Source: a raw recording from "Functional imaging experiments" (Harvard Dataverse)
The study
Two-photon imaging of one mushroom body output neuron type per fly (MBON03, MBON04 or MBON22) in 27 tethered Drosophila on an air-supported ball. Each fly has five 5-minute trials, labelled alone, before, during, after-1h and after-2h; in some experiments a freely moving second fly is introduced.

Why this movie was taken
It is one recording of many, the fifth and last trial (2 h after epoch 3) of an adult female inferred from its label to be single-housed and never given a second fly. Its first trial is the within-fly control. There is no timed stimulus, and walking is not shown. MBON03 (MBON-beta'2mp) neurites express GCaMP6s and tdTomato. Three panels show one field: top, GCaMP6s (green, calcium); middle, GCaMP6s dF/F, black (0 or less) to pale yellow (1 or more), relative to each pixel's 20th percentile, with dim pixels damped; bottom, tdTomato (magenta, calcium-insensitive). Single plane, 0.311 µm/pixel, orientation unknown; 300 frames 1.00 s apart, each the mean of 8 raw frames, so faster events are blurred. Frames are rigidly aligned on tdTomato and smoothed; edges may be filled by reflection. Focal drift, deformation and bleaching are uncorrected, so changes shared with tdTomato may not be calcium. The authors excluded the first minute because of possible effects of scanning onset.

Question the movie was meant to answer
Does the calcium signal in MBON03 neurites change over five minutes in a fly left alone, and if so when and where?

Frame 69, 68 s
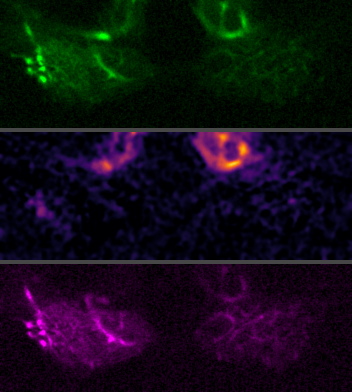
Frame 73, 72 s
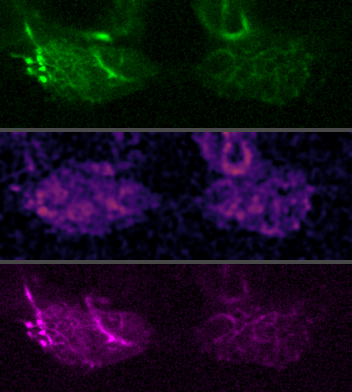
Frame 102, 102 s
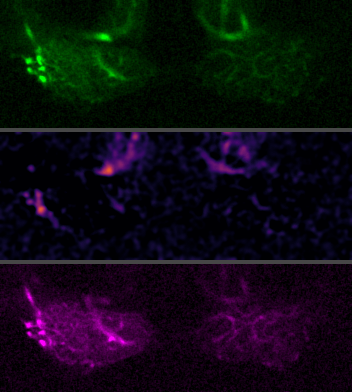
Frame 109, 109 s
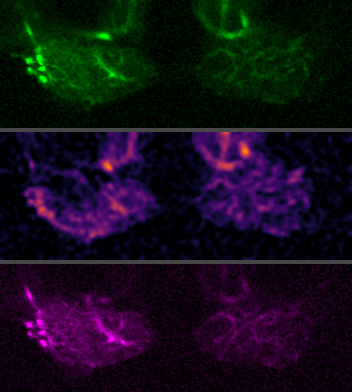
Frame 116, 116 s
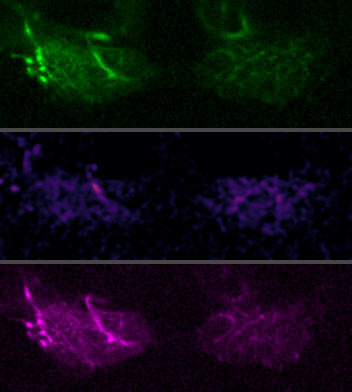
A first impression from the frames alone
Curved processes go dark while the MBON03 arbors are full, and glow while they are empty. Seen: at 68, 93 and 129 s the right curved process is raised over a nearly empty right mesh. At 112-116 s and 180 s the processes fade or fall to their floor while the meshes are raised or only starting to empty; at 180 s both process regions are black in dF/F. My notes found that right-process tdTomato hardly changes in most of these swings. Established: one neuron can hold partly separate dendritic and axonal calcium, and one MBON03 driver labels other MBONs with some reporters. Inference: this is a separately driven compartment, another labelled cell, or presynaptic or cross-cell suppression during arbor bouts. Simple slow clearance does not produce late climbs or drops timed to arbor filling. Joint onsets at 62 and 109 s show that the opposition is not constant.

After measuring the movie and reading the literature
Two fibre signals uncouple in one late recording
In one of five recordings from a single fly, calcium in curved fibres above the mushroom-body arbors largely stopped tracking calcium in the arbors, although the two had risen and fallen together in the other four; they became nearly independent, not opposite as first reported.

The tests that would settle cause and identity could not be run: tracing the curved processes, other flies, and walking matched to the movie. What follows is one fly, one plane.

The first reader saw the processes glow while the MBON03 arbors were empty and darken while they were full. Some of those moments exist: near 69 s the right process is at its 99th percentile and the right mesh at its 12th, and near 113 and 180 s this reverses. The 93 and 129 s examples are weak. As a rule, opposition appears in 0 of 5 trials. In this one, processes and meshes are weakly positively related after the first minute (r=0.17, bootstrap -0.06 to 0.38), and opposite-extreme frames are fewer than circular shifts give (29 against 43). Picking stills from two nearly independent signals made them look opposed.

The weak coupling is the better result: 1 of 5 trials. In the four earlier trials r is 0.62-0.82, and no 120 s window there falls as low as 0.17. In the last trial coupling is weak in every band, while left and right processes, and left and right meshes, still agree. Other ROI choices give the same answer, and the imaged plane resembles the coupled trials at least as well as those resemble each other.

Some measurements narrow this. With large mesh excursions removed, r in earlier trials drops to 0.23-0.53, so fewer shared bouts explain part of the difference. Epoch 1 has brief weakly coupled windows. In epoch 5 the first minute is coupled (0.73), and right-side coupling partly returns after 180 s (0.34). One trial cannot show a change with time.

Is it movement? Red follows green closely, but by one shared factor, about 0.19, in regions of very different red/green ratio, as leakage of GCaMP into red predicts. With leakage removed, right-ring tdTomato is the same in bright and dim frames (0.99) while GCaMP changes 1.56-fold; the lateral blobs show that the test detects movement. tdTomato elsewhere still predicts some of the right process (cvR2 0.22) and much of the left (0.55), which has no usable local control.

Leak-free tdTomato per GCaMP is about 1.25 in the meshes but 0.25 and 0.02 in the processes. I infer, without tracing, that a second labelled output neuron is slightly more likely than MBON03's own neurite; an MBON03 driver labels two others with some reporters. The nearest paper opened reports odour-evoked transients in MBON-beta'2mp dendrites and boutons alike, not ongoing signals. Suppression by the arbors is not supported. The source paper was not found.

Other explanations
1. Inhibition or opposition during arbor bouts (about 0.03): r=+0.17, opposite frames fewer than chance.

2. Focus or tilt as main cause of the right-process swings (about 0.12). Against: leak-free ring tdTomato flat; r unchanged at 0.18 after depth regression. For: cvR2 0.22 from tdTomato elsewhere. Left process unresolved.

3. A different plane in epoch 5 (about 0.1). Against: leak-free tdTomato image of epoch 5 correlates 0.96-0.98 with every other epoch, while coupled epochs 1 and 3 correlate only 0.92 with each other.

4. Fewer large shared bouts, by behavioural state or bleaching, lower r: a real part of the effect. For: amplitude-limited r is 0.23-0.53 in epochs 1-4 against 0.17; epoch 5 has 19 process peaks against 8-9. Against its being all: in the fastest band mesh SD is 0.072 in epoch 5 and 0.085 in epoch 1, yet r is 0.18 against 0.53. State itself not testable.

5. Slow clearance of one shared event: does not fit low r in all bands.

6. Processing. Averaging 8 raw frames to 1 s hides faster coupling or lags but was the same in all five movies. Edge reflection: excluding the top 15 rows gives r=0.22. Rigid alignment leaves tilt uncorrected. Excerpting into stills did produce the impression of opposition.

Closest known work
Nearest: PMC4416108 (Owald 2015), opened in passages. Same: MBON-beta'2mp dendrites and presynaptic boutons both imaged. Differs: odour-evoked transients occur in both and are taken as propagated to release sites; no ongoing activity or uncoupling in the passages read. Left as new: weak coupling of ongoing signals in 1 of 5 trials, with the process not shown to be the same cell.

PMC4273437 (Aso 2014), opened in passages. Same: explains a possible second labelled cell (MB002B with some reporters also marks MBON-gamma5beta'2a and MBON-beta'2mp_bilateral). Differs: anatomy only.

PMC10945696 (MBON drivers 2024), opened in one passage: MB011B covers MBON01, 03 and 04; no calcium comparison there.

PMC6664352 (review of calcium in soma, axon and dendrite), not opened, abstract only: compartments can differ.

PMC7541083 (APL local activity), not opened, abstract only.

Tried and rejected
- Raw red follows the process (r=0.95), suggesting motion. Rejected for the right process: the slope matches the mesh and leakage, not the ring's own red/green ratio of 0.44.
- Anticorrelation at a lag within 30 s: none deeper than -0.15.
- Different plane, top-edge fill or ROI choice as the cause: tested, not supported.
- Loss of large shared bouts as the whole cause: explains part, not the fast band.
- A process lead of 0.5-1.5 s: at the 1 s sampling limit, not claimed.
- Spectral peaks at 9 and 18 s in epoch 5: no noise model, not claimed.
- Another fly's movie: not in the list.

